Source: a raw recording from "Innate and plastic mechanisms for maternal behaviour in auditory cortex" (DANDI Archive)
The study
Pup mice away from the nest emit ultrasonic distress calls, and virgin females can learn to retrieve them while co-housed with a mother and litter. The authors image calcium in excitatory or inhibitory auditory cortex neurons of female mice during tones, pup calls and tempo-morphed calls, to ask how much call sensitivity is innate and how experience and oxytocin shape it.

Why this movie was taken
It is one of many recordings made to compare call responses between naive and pup-experienced females; it was not chosen for what it shows. It shows the left auditory cortex of a co-housed virgin female (C57BL/6), in vivo, by two-photon imaging of an unnamed calcium indicator in excitatory neurons; cells brighten as calcium rises with firing. Prototypical calls (those with the most common interval between syllables) were played, but sound times are not stored. The session name and notes suggest repeat trials after gel under the lens was lost. One grey panel, about 0.26 s per frame, 59 s excerpt (raw frames 185-418 of 620). A 3-frame running mean (0.8 s) and slight spatial smoothing blur fast events; contrast is fixed; motion and bleaching are uncorrected. Scale and orientation are unknown.

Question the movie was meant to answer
Do excitatory neurons in this field change their calcium signal during a session of prototypical pup calls, and if so which cells and when?

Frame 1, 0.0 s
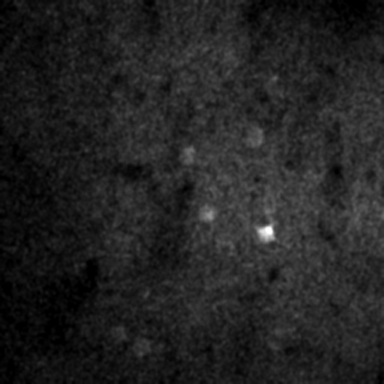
Excitatory neurons of the auditory cortex receive sound-driven input from the thalamus and from one another, while local inhibitory cells limit how long and how widely they fire. Each spike opens voltage-gated calcium channels, and the indicator brightens as it binds the incoming calcium, then fades over hundreds of milliseconds or more as the cell clears it. In other work, cortical responses to sound are often sparse, so a call may engage only a few neurons. Here the recording asks which cells respond to pup calls in a virgin female living with a mother and litter, where experience and oxytocin may have strengthened call-evoked excitation.

At this moment most of the population gives little somatic signal. One compact, angular soma far outshines the rest, three dimmer somata lie nearby, and a faint pair sits farther away. The diffuse haze between them is probably neuropil, the mesh of labelled dendrites and axons, and the dark gaps are probably blood vessels or unlabelled cell bodies. The brightest neuron may be firing, but strong indicator expression or chronically raised calcium in an unhealthy cell would look the same in one frame. Only a rise or decay can separate these, and without sound times no activity can yet be assigned to a call.

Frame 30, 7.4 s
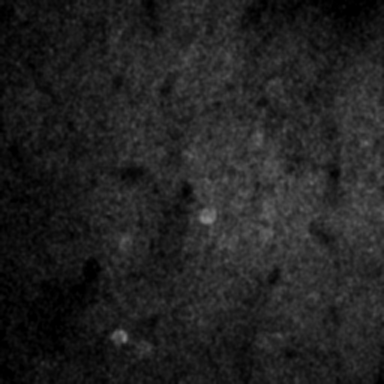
Activity passes from one excitatory soma to another, and a scattered set of small processes lights briefly between them. The brightest soma fades over about 4 to 5 s to near neuropil level, most steeply in the first second or so. This decay argues against strong expression or chronically raised calcium, and suggests a burst that had ended or was tapering, after which pumps and exchangers cleared the calcium. A focal-plane shift is unlikely, because the nearby central soma and the dark gaps persist.

A neuron on the far side of the central soma peaks near 2.8 s and dims within about a second, probably after a brief burst. One of the paired distant cells brightens from about 6.7 to 7.2 s and is still lit at 7.4 s, by when the two somata above the central cell are faint. The central neuron stays lit throughout, from repeated firing or a high resting signal.

From about 4.4 to 5.9 s, small spots and the neuropil around them brighten together, mostly beyond the elongated dark gap, away from the pair. They are probably active dendrites or axons. Sound times are not stored, but in other recordings of this dataset neuropil brightens at this same point of a 40-frame (10.2 s) cycle in the frame count, so this group is a better candidate for a call response than any soma here.

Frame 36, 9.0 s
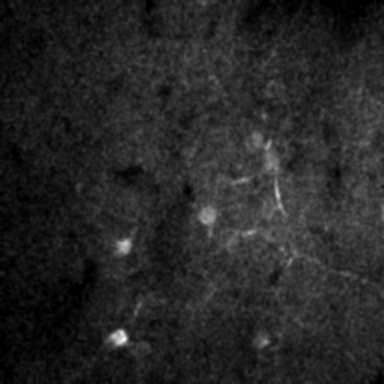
Several excitatory neurons and many thin processes brighten together, in contrast to the earlier one-soma-at-a-time activity. From about 8.2 s, the already lit member of the distant pair climbs to become the brightest soma while its partner stays dim. A previously faint soma between it and the central neuron rises steeply until 9.0 s, and a third appears across the field from the pair. Dendrite-like segments and a long thin neurite emerge from about 8.4 s. The central neuron itself brightens slightly by 9.0 s and gains a visible stem, and the diffuse neuropil rises by roughly a tenth. A shared input probably recruited this sparse group, with back-propagating spikes opening calcium channels along the dendrites.

A brief depth shift is the main rival, because axial movement of a few microns can make thin structures flicker (PMC7318612). The tissue gives it little support: the main dark gaps keep their places, sideways movement stays well under a cell's width, and the dim partner holds a steady signal. Shared calcium entry is therefore the better reading, though a small focal contribution remains possible. The group rises about 4 s after the spots near 4.9 s, so it need not be a response to the same event.

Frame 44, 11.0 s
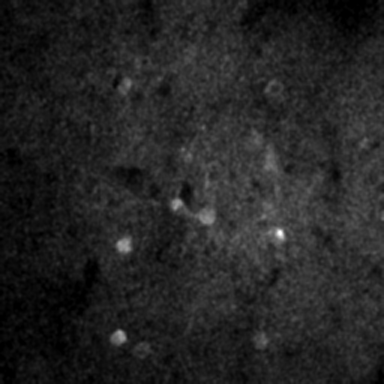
The first ensemble gives way to a second set of active structures within about a second. The horizontal dendrite-like segments and the long thin neurite fade between 9.2 and 9.7 s, and the central neuron, which had risen modestly to a peak near 9.5 s, falls back by about 10.2 s. That small rise and fall suggests a few spikes on top of its resting signal.

From 9.7 s a small soma beside the dark gap, a thin process apparently linking it to the central neuron, a soma far above them, and a compact body near the cell that was brightest at the start all brighten steeply, reaching their highest levels by about 10.2 to 10.8 s. The link could be a dendrite passing by; it does not show a synapse. Neuropil brightens over the same second. The gap looks sharper beside these lit structures, but the wider pattern of dark gaps does not move, so calcium entry in a second group explains the sequence better than a large change of focal plane. A small focal contribution cannot be excluded.

The bright member of the distant pair dims gradually to 11.0 s, as expected if its calcium is being cleared after a burst, while the intermediate soma stays lit.

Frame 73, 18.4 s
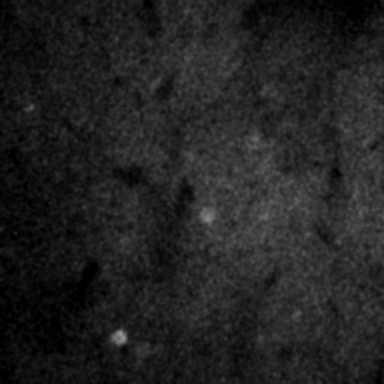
The somata lit near 10 s clear their calcium, and one neuron then fires again. The small linked soma loses half its added signal in a little over a second, the compact body falls faster and is nearly gone by 12.3 s, and the soma between the distant pair and the central neuron dims to near neuropil level by 14.8 s. These graded declines, at different rates and with the central soma and dark gaps unchanged, resemble calcium clearance and support real firing around 9 to 10 s.

From about 14.8 to 15.6 s neuropil and small processes brighten briefly, mostly beyond the elongated dark gap. This comes about 10.2 s after the spots near 4.9 s and at the same point of the 40-frame cycle at which neuropil brightens in other recordings of this dataset, so a repeated sound probably drives it.

The bright member of the distant pair rises only from about 15.6 s, peaks near 16.4 s and is fading by 18.4 s, while its dim partner does not change. A second burst in that cell is likely. It follows the neuropil event by about a second, but one coincidence cannot make it a call response. The central neuron's otherwise steady signal fits a high resting level better than repeated bursts.

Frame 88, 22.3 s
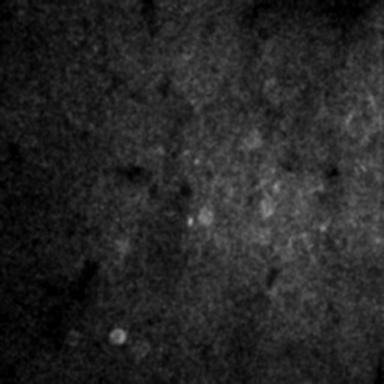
Two excitatory neurons probably fire weakly here, just before the tissue truly shifts. The soma between the distant pair and the central neuron, which rose near 9 s, emerges again at 19.7 s, is brightest near 20.7 s and fades by 22.3 s. Another soma beyond the dark gap joins it at 20.5 s and also fades. Both rise while the main gaps hold, so calcium entry from firing is more likely than refocusing. Their overlap may reflect shared input, but two weak rises could also coincide by chance.

From about 21 s the whole field begins to slide, and the pattern of dark gaps changes more than at any earlier moment, so a change of depth is likely too. Small bright bodies, one of them beside the central neuron but not where the linked soma lay, and fine neurites then appear across the field, and the nearby gap shrinks. The bright pair member becomes a ring, as expected when the plane cuts through a nucleus that excludes indicator. The soma across from the central neuron brightens with this shift, so its firing is uncertain. Neuropil also brightens, and movement or arousal could link activity and displacement, but that is a guess.

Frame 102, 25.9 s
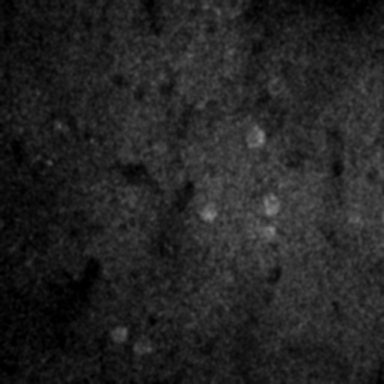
The tissue comes to rest in a new position rather than returning to the old one, and little new firing can be separated from that movement. The fine neurites across the field are mostly lost between 22.8 and 23.6 s, the small bright body beside the central neuron fades by about 24.6 s, and the nearby dark gap reopens. The finer pattern of dark gaps, however, no longer matches that before 20 s, and the field stays displaced.

The soma across from the central neuron and the one above it strengthen by 22.8 s and stay visible to 25.9 s. The former shows a dim centre, as expected when the plane crosses an indicator-poor nucleus. Their sustained signals, without a clear rise-and-decay, fit the new plane and resting fluorescence more easily than a burst. The central neuron's resting signal is slightly lower than before, which the same displacement would explain.

The bright member of the distant pair dims gradually from about 22.8 to 25.3 s, probably as its calcium is cleared. The soma between the pair and the central neuron brightens slightly near 23.0 s and is nearly gone by 24.3 s. Around 25.3 to 25.6 s a few small processes beyond the dark gap brighten faintly, again about 10 s after the previous such event, so they may follow the repeated sound.

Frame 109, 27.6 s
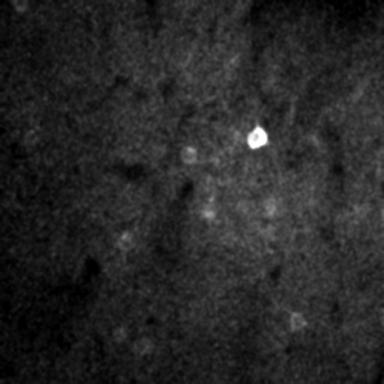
One excitatory neuron fires strongly here, the steepest rise since the recording began. The soma above the cell across from the central neuron holds a steady resting signal until about 26.9 s, rises slightly at 27.1 s, then climbs steeply to near saturation by 27.6 s. Its cytoplasm brightens around a dimmer nucleus, as expected when spikes let calcium in. It is a rounder cell than the angular neuron that was brightest at the start, which lay beneath the cell across from the central neuron and is not lit now.

The field around it becomes active too. Neuropil begins to brighten by 27.6 s, faint neurites appear, one of the two somata seen above the central cell at the start roughly doubles its signal, and the soma between the distant pair and the central neuron and another across from the pair emerge. The pair itself does not brighten. Shared input may recruit these cells. A small depth shift could help reveal them, because the cell across from the central neuron fades a little, but the main gaps persist and none of these changes approaches the burst in size, so refocusing alone is unlikely.

The burst comes about 2 s after the faint neuropil event near 25.4 s, late for a direct response to the sound thought to drive that event.

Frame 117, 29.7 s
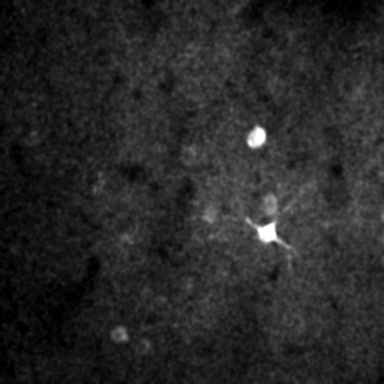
A second excitatory neuron fires strongly about a second after the first. The cell beneath the soma across from the central neuron appears at 28.4 s, climbs to saturation by about 28.9 s and stays there to 29.7 s. Its place and angular outline mark it as the neuron that was brightest at the start, so it can burst repeatedly. Its proximal dendrites brighten with it, probably because back-propagating spikes open calcium channels along them. Meanwhile the first neuron, saturated from 27.9 to 28.9 s, begins to dim, as expected when firing slackens and calcium is cleared. One shared input with different delays, or excitation passing through the local network, could give this order; so could unrelated bursts.

The two bursts sit within a wider event. Neuropil stays bright and beaded processes light up until about 28.7 s, then both subside. The soma across from the distant pair fades over about a second and the one between the pair and the central neuron dims over one to two seconds. These graded declines suit calcium clearance, and the dark gaps show no abrupt change, so weak recruitment of these cells is plausible, although slow drift could contribute. One member of the pair also brightens modestly just after 29.4 s.

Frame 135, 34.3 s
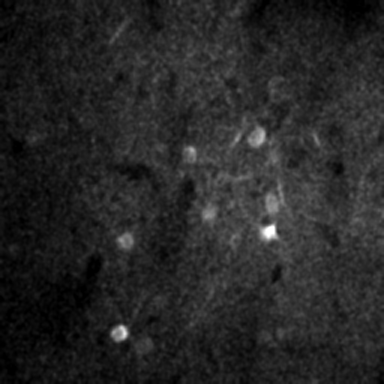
A large part of the field becomes active near 30.5 to 31.0 s while the two strongest neurons are still high. Dendrite-like segments, small bodies, a long curved neurite and the soma above the central neuron brighten within about half a second, neuropil rises by roughly a tenth, and most of these structures fade over the next second. The dark gaps do not move, so this is probably a shared burst of input and firing rather than a change of plane. In visual cortex too, neuropil fluctuations are coherent over at least 200 micrometres (PMC5519560). The event falls about 5 s after the last faint neuropil response near 25.4 s, so it is more likely internally generated than driven by the same sound.

The first burster dims fastest until about 32.0 s, then slowly, leaving a moderate signal by 34.3 s, which probably reflects calcium clearance. The angular neuron stays saturated until about 33.3 s, then visibly dims. It may have kept firing, but clipping could also hide an earlier decline.

The bright member of the distant pair and the soma between that pair and the central neuron both rise between 33.5 and 34.3 s, while the other pair member stays dim. The same two cells rose near 9 s, so shared input is plausible. Fine neurites appear with them and the field slides slightly, so their decay is needed to judge.

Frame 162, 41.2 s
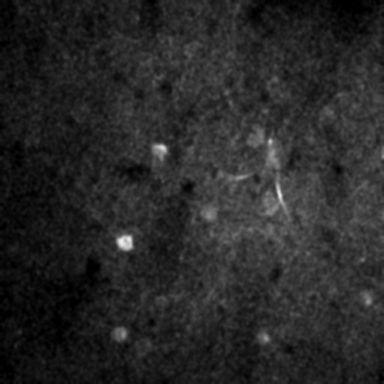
Firing shifts from the angular neuron to the soma between the distant pair and the central neuron, with a second wide event between. The bright pair member saturates by 34.8 s and fades by 37.9 s, while the intermediate soma peaks near 34.6 s and takes more than a second to fade. Both look like bursts followed by clearance, so the shared input suggested at 34.3 s survives. The angular neuron recovers partly near 35.3 s, falls after 36.6 s and is lost in neuropil by 39.9 s.

Near 35.6 s a few small processes beyond the dark gap brighten faintly, about 10 s after the last time, as a repeated sound would predict. From 36.6 to 37.6 s many more structures brighten together: neuropil, beaded spots, the long neurite, the intermediate soma and the soma beyond the dark gap. The dark gaps hold, so shared activity is likelier than refocusing; it could be a late response to the sound or arise within the network.

The intermediate soma then climbs from 38.1 s to a peak near 39.7 s, dims by 41.0 s and rises again at 41.2 s with the soma beyond the gap, so it probably fires repeatedly. Two somata on the opposite side from the pair emerge by 39.9 s and may have fired briefly. The long neurite stays bright, from sustained calcium or a good focal position.

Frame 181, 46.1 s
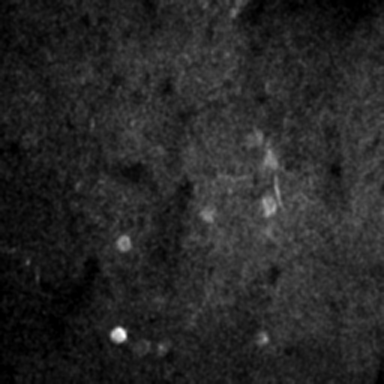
Two neurons fire together, then activity passes to the bright member of the distant pair. The intermediate soma and the soma beyond the dark gap rise side by side and both peak at 41.7 s; the second is nearly lost by 44.5 s, while the intermediate soma dims more slowly into a ring around a darker nucleus by 46.1 s. The shared peak suggests common input, and the different decays suggest that the intermediate neuron loaded more calcium or fired for longer.

The pair member is quiet through 42.8 s, climbs from about 43.0 s, saturates by 44.0 s and dims after about 45.3 s, while its partner stays faint. A small neighbour flares by 44.5 s, and a thin process pointing away from the pair member is visible from 43.8 to 44.8 s. That process is probably its dendrite carrying back-propagating spikes, since thin processes can clear calcium faster than a soma. The long neurite and neuropil, mostly on the side across from the pair, peak near 43.3 to 43.8 s, so this burst too has a wider background. The tissue drifts slightly at this time, so focus may add to the thinnest signals.

Near 45.8 s neuropil beyond the dark gap brightens clearly for about a second, again about 10 s after the previous occasion, and no strong soma rises with it. The soma across from the central neuron sharpens, but its activity remains uncertain.

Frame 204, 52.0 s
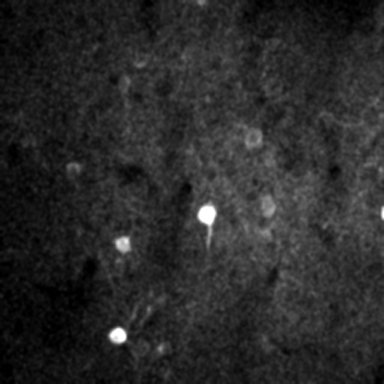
The central neuron fires strongly for the first time in this excerpt, after a weaker rise. Its signal climbs to a small peak near 50.4 s, falls back by 51.2 s, then saturates by 52.0 s along with a single stem-like process. This shows that its steady signal was a resting level from which the indicator can still report a large calcium rise. The stem is probably a proximal dendrite loaded by back-propagating spikes.

The strong burst belongs to a wide event. Between 51.7 and 52.0 s neuropil brightens across most of the field, the intermediate soma rises again, a soma at the field's edge brightens steeply, paired processes appear beside the bright pair member, and ring-shaped somata and fine neurites emerge. The dark gaps keep their pattern, so shared input recruiting many cells is the better explanation. The event comes about 6 s after the neuropil response near 45.8 s, so it was probably not evoked by the same sound.

Earlier, the bright pair member dims until 48.1 s, then saturates by about 49.4 s and remains high, so it probably burst afresh; its partner remains faint. The intermediate soma rises at 48.4 s and the angular neuron flares at 49.2 s and fades over about a second. The field slides briefly near 48.4 s, so movement may have started or exaggerated the smaller of these rises.

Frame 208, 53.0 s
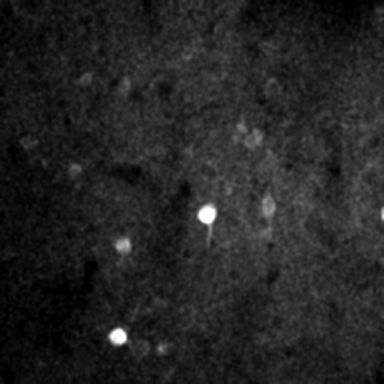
The wide event peaks and collapses while the central neuron and the bright member of the distant pair hold their high calcium. Neuropil is about a quarter brighter at 52.2 s than a second earlier and is back near its resting level by 53.0 s. The curved neurites far from the pair and the paired processes beside the bright member fade with it. Two somata on the far side of the dark gap peak at 52.2 to 52.5 s and then dim in steps rather than vanishing at once, as calcium clearance predicts. Since the dark gaps hold their pattern, a brief shared activation explains this better than a change of depth, although a small depth change could add to it.

The central neuron and the pair member stay saturated to 53.0 s, and the soma at the field's edge is dimming from its peak. Continued spiking or slow clearance could sustain the two saturated signals; clipping hides any early decline.

The central neuron's stem is brightest at 52.2 to 52.5 s, then dims while its soma stays clipped. A thin dendrite can clear calcium faster than a soma because it has more membrane for its volume. The intermediate soma, which rose with the group, weakens after 52.5 s in the same graded way, so its recruitment is likely.

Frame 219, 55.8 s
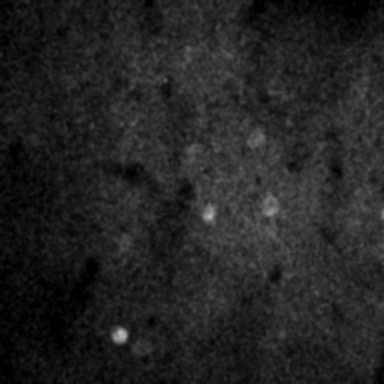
The population returns toward rest as the central neuron and the bright member of the distant pair clear the calcium from their bursts. The central neuron leaves saturation after about 53.2 s and dims smoothly to a moderate signal by 55.8 s, close to its earlier resting level. The pair member is clipped until about 54.3 s before it fades, although it rose earlier, so it probably fired for longer or loaded more calcium; its partner stays faint. The soma at the field's edge dims too.

The central neuron's stem has nearly gone by 53.2 s, well before its soma fades. The somata beyond the dark gap also fade gradually over the second after the wide event, so the stem's loss fits faster dendritic clearance better than a sudden change of focus.

The intermediate soma falls quickly to 53.8 s, holds briefly and then sinks almost to neuropil level by 55.8 s, which supports its having fired near 52.0 s. The tissue does shift slightly between about 54.5 and 56 s, and this could hasten the last step. The ring-shaped cell across from the central neuron persists, which argues against a general loss of signal.

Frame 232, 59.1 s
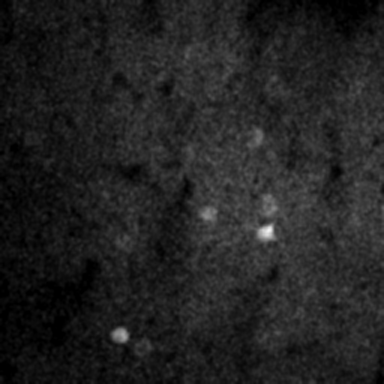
The angular neuron fires another strong burst while most of the population stays near rest. It is lost in neuropil at 56.3 s, outlines a dimmer nucleus by 56.8 s, nears saturation at 57.3 s and is dimming by 59.1 s. This fast rise and slower fall fits calcium entry followed by clearance. Its dendrites brighten with the soma, probably through back-propagating spikes, but the longest is lost by 58.1 s and the others nearly so by 59.1 s, as expected if thin dendrites clear calcium faster.

The bright pair member dims to about 57.1 s, rebounds by 57.9 s and fades again, probably after a weaker burst. The central neuron stays near its resting level.

Near 56.1 s small processes beyond the dark gap brighten weakly, closing a series near 4.9, 15.1, 25.3, 35.6, 45.8 and 56.1 s. This 10.2 s rhythm sits at the same point of the frame count as neuropil responses in other recordings of this dataset, so a repeated sound probably drives these processes. The angular neuron's burst begins about half a second after the last of them, but it did not fire at most of the others.

Individual neurons therefore change their calcium sparsely and repeatedly, but the strong somatic bursts do not follow the rhythm that probably marks the calls.

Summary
Excitatory neurons of auditory cortex spike when thalamic and local excitation outweighs inhibition. Spikes admit calcium, which brightens the indicator until pumps and exchangers clear it. Three kinds of activity appeared. First, single somata burst in turn. The angular neuron was bright at 0 s, stayed high from about 28.4 to 37 s with its dendrites lit, flared at 49.2 s and burst again at 57.3 s. A rounder neuron fired at 27.6 s, the intermediate soma repeatedly from 34 to 52 s, the soma beyond the dark gap at 41.7 s, the bright pair member many times, and the central neuron weakly at 9.5 and 50.4 s and strongly at 52.0 s. Second, neuropil, thin processes and several somata brightened together, most widely near 30.5, 37.1 and 52.2 s, while the dark gaps held their pattern. Third, small processes beyond the dark gap brightened about every 10.2 s. True displacement was clear near 21 to 23.5 s, where it lasted, and briefly near 48.4 s.

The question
The movie answers this partly. At least six excitatory neurons change their calcium: the angular, rounder, intermediate, beyond-gap, bright pair and central cells, at the times above. Sound times are missing, but small processes rise near 4.9, 15.1, 25.3, 35.6, 45.8 and 56.1 s. Neuropil in all five other recordings examined brightens at the same point of a 40-frame cycle, so a repeated sound is the likely cause. None of the six bursting somata followed that cycle, here or in two other recordings of the same field (17 trials in all). Their bursts are probably mostly not call-evoked, though a weak or unreliable response could be missed. Smoothing blurs onsets, clipping hides peaks and small depth changes may add to thin signals. One recording also cannot show effects of experience or oxytocin.

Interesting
1. The calls may be seen more reliably in neuropil than in somata. In visual cortex, neuropil responses are likewise more reliable than those of nearby cells (PMC5519560). One rhythmic site beyond the gap also rose in 11 of 11 trials in the two other recordings of this field. I am fairly confident of the rhythm, less so of sound as its cause, because trial-linked movement could share it. Recovered sound times and silent trials would test it.

2. The bright pair member bursts repeatedly while its adjacent partner stays faint, in all three recordings of this field. Neighbours may receive different input or differ in excitability, although poor indicator function in the partner is possible. I am fairly sure of the contrast, not its cause. Mapping both cells' sound tuning and evoking spikes in the partner would separate these.

3. The widest events engaged 21 to 27 of 82 active sites, more than shuffled timing produced (14 at most in 99% of shuffles). Those at 30.5 and 52.2 s fall about 4 to 6 s from the rhythmic responses, so they probably arise internally, perhaps with arousal. I am confident of the synchrony, unsure of its source. Fast volumetric imaging with a calcium-insensitive label, plus pupil and body tracking, would test arousal and exclude movement.

